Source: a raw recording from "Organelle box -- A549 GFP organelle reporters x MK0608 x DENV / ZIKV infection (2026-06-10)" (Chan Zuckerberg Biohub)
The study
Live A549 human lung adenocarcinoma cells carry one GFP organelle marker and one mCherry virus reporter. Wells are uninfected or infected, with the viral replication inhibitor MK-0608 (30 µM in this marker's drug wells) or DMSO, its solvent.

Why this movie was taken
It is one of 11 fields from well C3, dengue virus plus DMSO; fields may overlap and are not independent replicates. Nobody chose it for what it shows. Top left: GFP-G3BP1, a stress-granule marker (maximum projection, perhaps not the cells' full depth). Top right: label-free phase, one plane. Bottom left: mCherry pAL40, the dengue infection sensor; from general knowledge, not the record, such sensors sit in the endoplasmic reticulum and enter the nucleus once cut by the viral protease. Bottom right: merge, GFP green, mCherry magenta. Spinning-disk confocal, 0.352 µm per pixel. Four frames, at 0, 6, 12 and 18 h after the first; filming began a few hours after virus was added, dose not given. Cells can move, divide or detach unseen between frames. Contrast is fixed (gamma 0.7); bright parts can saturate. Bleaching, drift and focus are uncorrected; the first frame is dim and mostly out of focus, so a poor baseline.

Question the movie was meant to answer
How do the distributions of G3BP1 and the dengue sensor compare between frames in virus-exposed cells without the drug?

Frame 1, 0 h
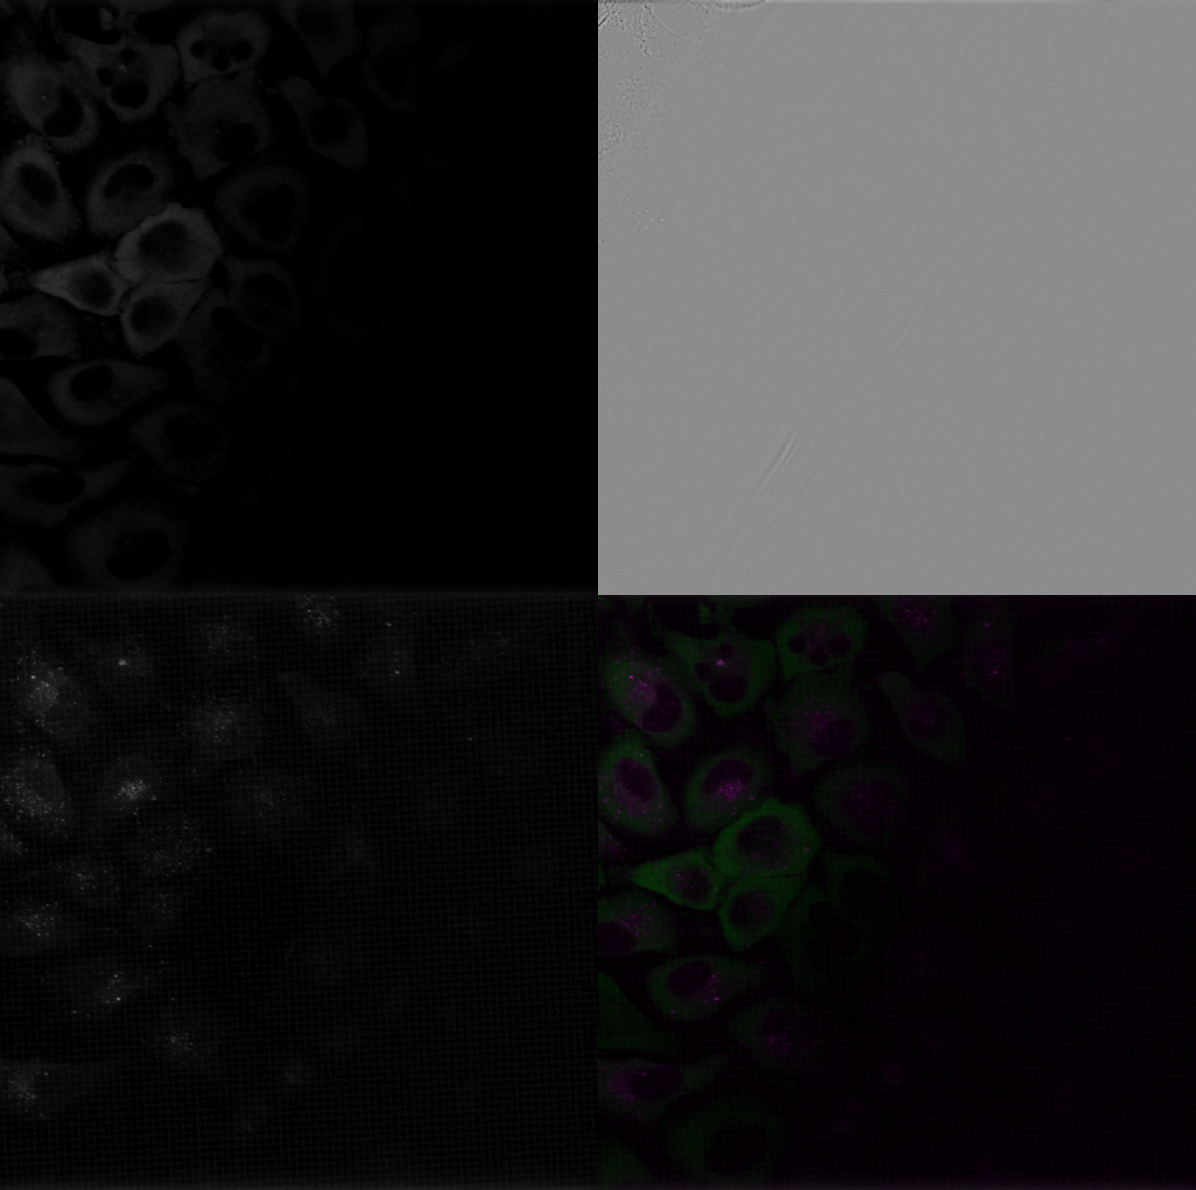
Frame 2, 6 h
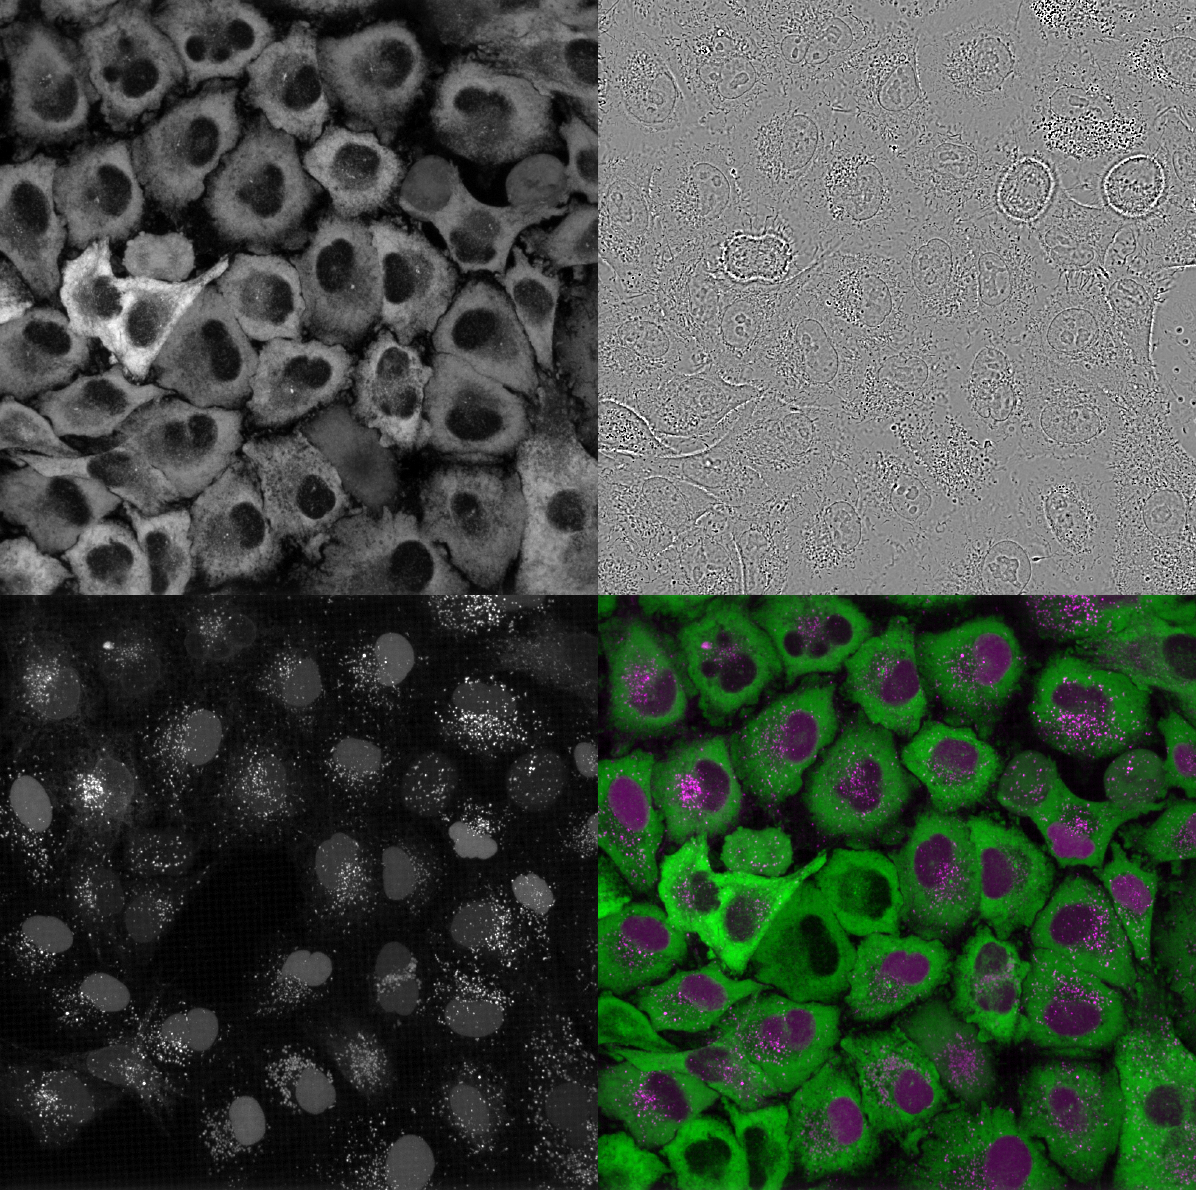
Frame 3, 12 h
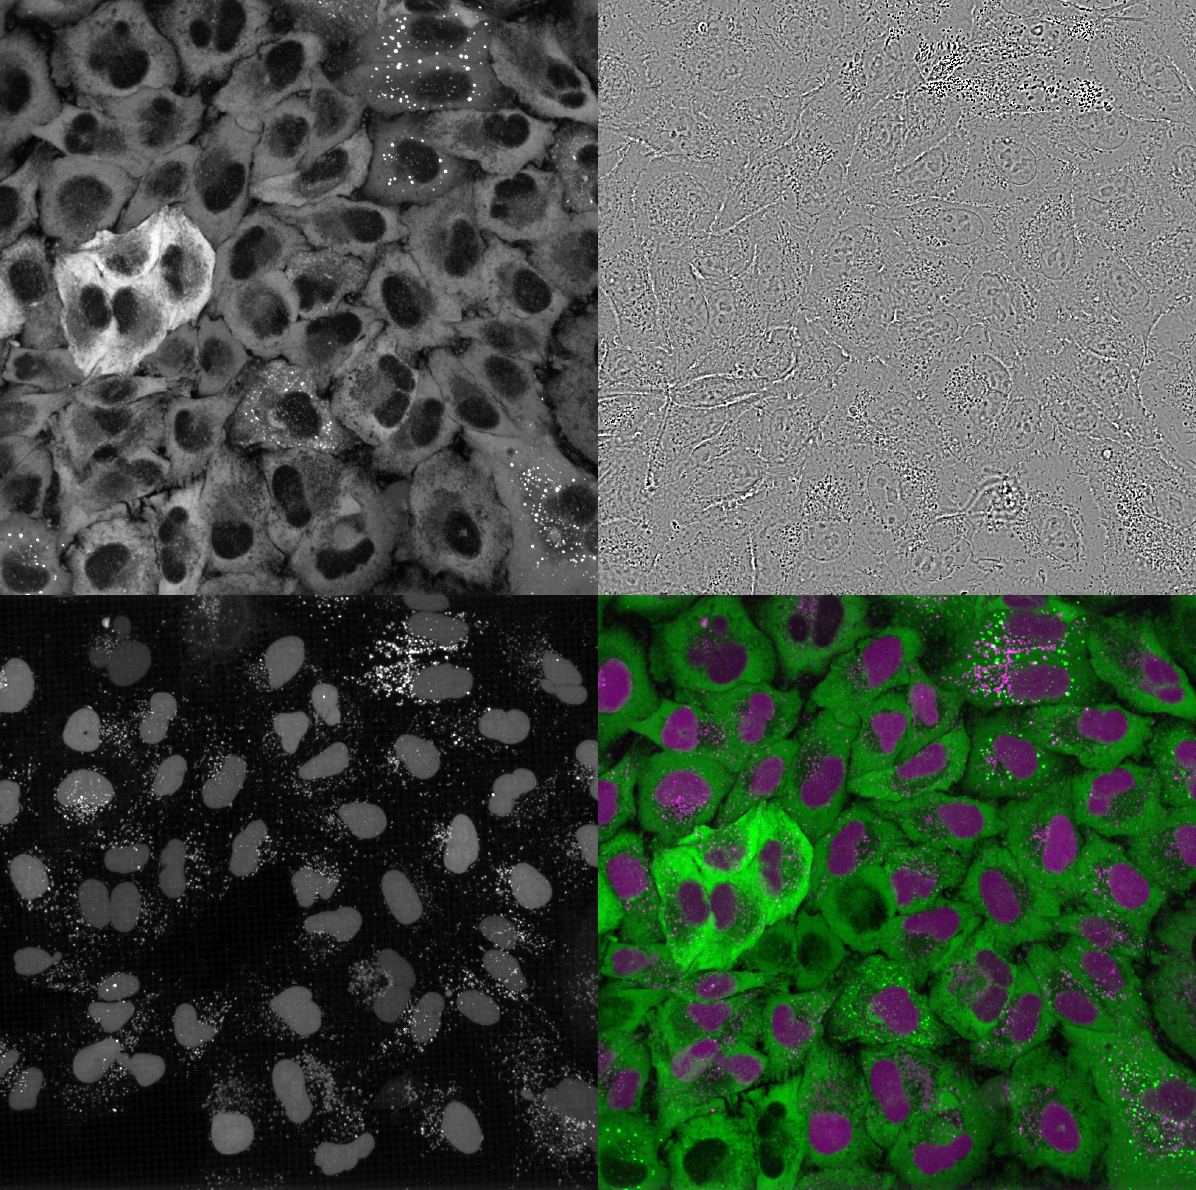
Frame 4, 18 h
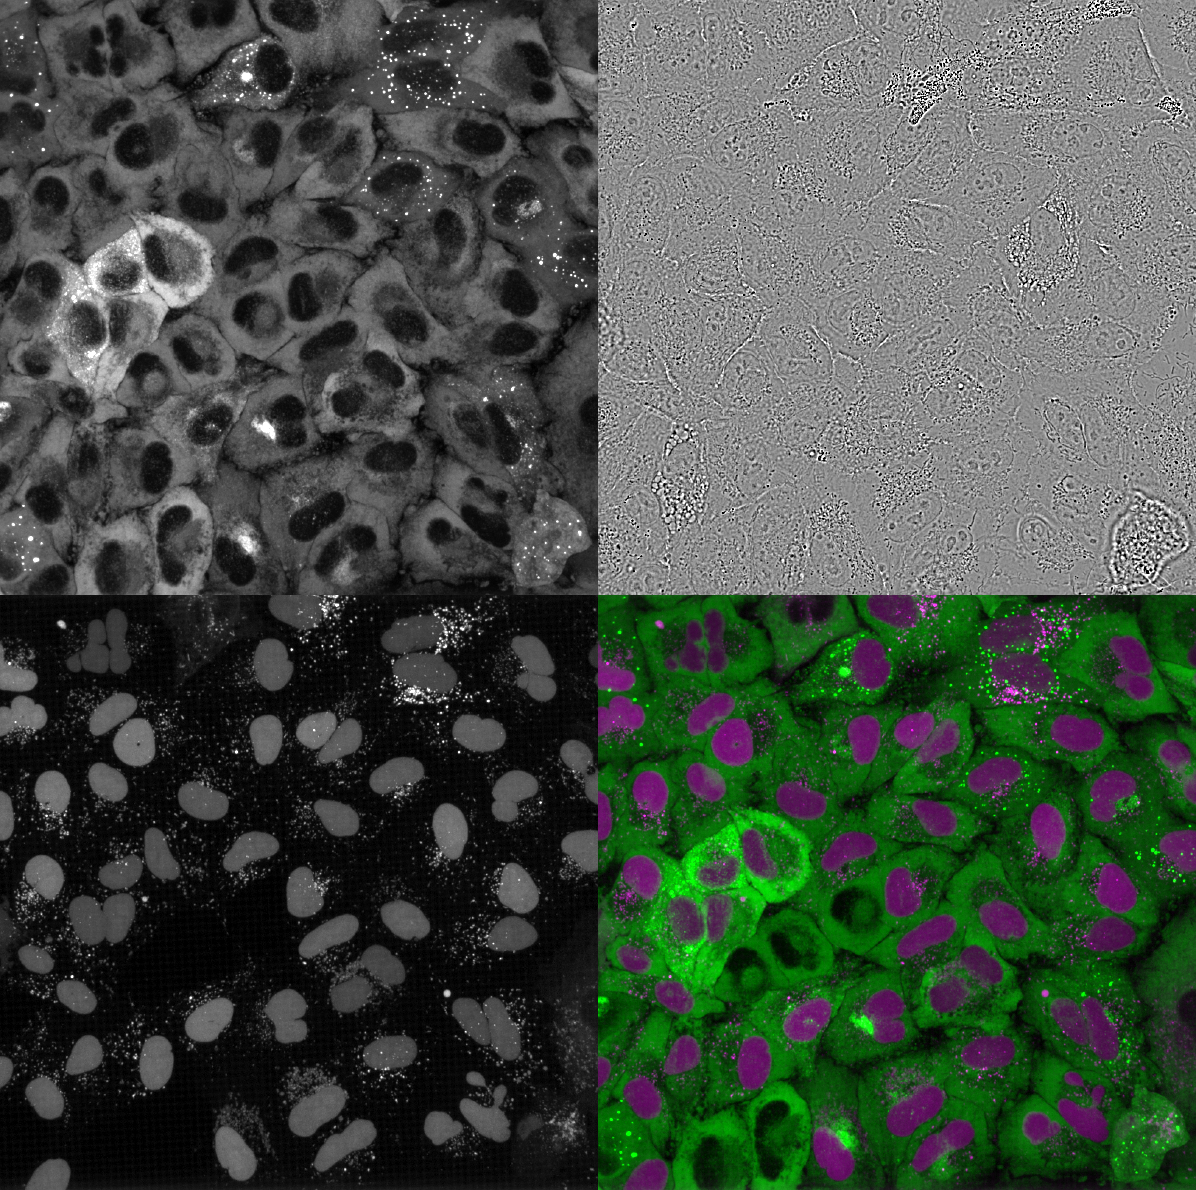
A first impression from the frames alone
Late dense G3BP1 masses beside the nucleus, distinct from scattered granules. Seen: at 18 h a few cells hold one dense, irregular G3BP1 mass beside the nucleus, often in a nuclear notch. No such strong mass is present at 6 h, and only weak hints are seen at 12 h. The masses are not all alike: two are compact and very bright, while the right-hand one looks like a mottled cluster of smaller pieces. They do not match the mCherry puncta. Known: dengue remodels perinuclear ER, and its subgenomic RNA binds G3BP1. Inference: either G3BP1 is held by viral RNA at or near replication membranes, or condensates are delivered to a centrosomal, aggresome-like site. The mottled and compact forms could be stages of one process.

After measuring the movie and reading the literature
Dengue cells gather G3BP1 beside the nucleus
Eighteen hours into filming, at least 18 cells in three dengue-infected fields of one well held a dense patch of the stress-granule protein G3BP1, nearly all beside the nucleus, while none was seen in one drug-treated and two uninfected fields; why is untested.

In this dengue-infected field at 18 h, several cells hold a dense patch of G3BP1 against the nucleus, often in a notch. The four cells named by the first reader are there, with one more at the field edge and two weaker ones. Across three dengue fields of the same well, 18 chosen masses cover 15-73 um2 and are 1.8-5.8 times brighter than nearby cytoplasm. They were picked by eye among 137 segmented nuclei, so this is not a rate. They are not mCherry puncta: pixels inside show no consistent correlation, although 13 of 18 lie where mCherry is also raised.

All three dengue fields show masses at 18 h, and two show one already at 12 h. No comparable mass was seen in one dengue field with MK-0608 or two uninfected fields; the nearest look-alike is a small weak mottled patch in one uninfected field at 6 h. A contrast detector gave 6, 8 and 9 hits at 18 h against 1, 0 and 0. Its hits include clustered granules and edges, and early infected frames score like controls. Each condition is one well.

Several results limit the reading. Sensor-filled nuclei rise late in the drug field, so its lack of masses may be delay and not a proven need for replication. Nuclear sensor is above the field median in only 9 of 18 mass cells, and most sensor-positive cells have no mass.

Two cells followed from 12 to 18 h kept their mass while surrounding puncta fell, 32 to 10 and 14 to 3. Mass signal rose in both, but in one the threshold fell with the cytoplasm and mean intensity declined, so growth is secure in only one. Transfer of granules into the mass is not shown. The maximum projection could stack granules from several depths into an apparent mass, especially the mottled clusters; it is less likely for compact, lasting ones. No raw stack was available.

What is seen is a late G3BP1 mass in infected, untreated fields. What is untested is why. G3BP1 held at perinuclear viral membranes or RNA, and granules collected at the microtubule centre, both remain and may both hold. Overexpression alone is disfavoured, because very bright uninfected cells lack masses.

No paper accompanies the data. The nearest paper opened, PMC6613768, shows G3BP1 at Zika replication sites in fixed Huh7 cells; PMC4081823 shows G3BP1 with dengue RNA in puncta. What is left as new is the lasting juxtanuclear mass in live dengue-infected A549 cells: a new case of a known kind. Staining for dsRNA, NS3, TIA-1 and pericentrin, z-stacks, frequent imaging and nocodazole would decide.

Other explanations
1. Peripheral granules (stress granules or RNase L bodies) gather at a microtubule-centre, aggresome-like site, about 30%; may coexist with the leading view. For: in 2 of 2 tracked cells the mass persisted and puncta within 15 um fell (32 to 10; 14 to 3). Background-subtracted G3BP1 rose 124 to 174 in one; in the other 126 to 214, but there the mask threshold also fell with the cytoplasm (0.106 to 0.061) and mean intensity fell 0.53 to 0.45, so part of that growth is a measuring effect. Neighbours and field edge affect puncta counts. Against: many granule-rich cells have no mass and some masses have few granules (not counted). The main-field link of a granule-rich cell at 12 h with the mass at (265,428) is uncertain.
2. Projection: granules at different depths stacked by the maximum projection look like one mass, about 10% as the full account. It could inflate mottled clusters such as C3_1 (418,190), (328,239) and C3_13 (442,556). Less likely for compact solid masses kept over 6 h; the z-stack test cannot be run.
3. Sick cells, culture or GFP overexpression, about 10%. Against: very bright uninfected cells lack masses; cytoplasm GFP around masses is 0.7-1.65 of field median. The well differs from controls in more than infection.
4. Bleed-through, focus, display, about 5%: no pixel correlation with mCherry; gamma undone; saturation lowers rather than creates the contrast.

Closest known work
NEAREST OPENED: PMC6613768 (passages): Zika, Huh7, fixed at one day; G3BP1 localises with dsRNA/NS5 replication sites (Fig. 5 caption suggests a similar picture) and co-purifies with replication membranes. Same: flavivirus, G3BP1 at replication sites. Left as new: dengue, live A549, a dense juxtanuclear mass kept over 6 h; whether it is the same structure is untested.
PMC4081823 (passages): dengue-2, HuH-7; G3BP1 colocalises with dengue RNA, in puncta with 3'UTR RNA (Fig. S6). Not a single mass.
PMC11234502 (passages): review; A549 usually form RNase L bodies, which take up sfRNA; dengue genomes not in stress granules. Fits the scattered granules.
PMC10830107 (passages): G3BP1 condenses West Nile, Zika and SARS-CoV-2 RNA; excluded from the SARS-CoV-2 replication organelle; no dengue mass in passages read.
PMC13336449 (passages): sfRNA condensates with G3BP1; describes a juxtanuclear sfRNA-rich compartment that it masks out; no G3BP1 mass in passages read.
PMC10653888 (passages): dengue and Zika activate PKR; no G3BP1 mass in passages. PMC8177694 (passages): not informative.
Abstract only: PMC12282152 (arterivirus recruits G3BP1 to replication sites), PMC7008361 (RNase L bodies). PMC4054376 (TIA-1 at perinuclear TBEV sites) could not be opened; known only as cited in a check.

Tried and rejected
First detector run gave no output. Second (local median) counted cytoplasm between nuclei: about 30-50 hits in nearly every frame, infected or not; discarded. Third (local 80th percentile) separates 18 h fields at >2.0 and 1.7; at 1.4 cell margins dominate (35, 46, 39 against 15, 21, 11). Gallery was not blind. Filled-red-nucleus counter has a floor of 8-21 in uninfected fields. Masses as mCherry puncta seen in green: rejected. Not run: second MK-0608 dengue field, uninfected MK-0608 fields (movie limit of five reached), z-stack, blind count, coexistence of granules and masses.

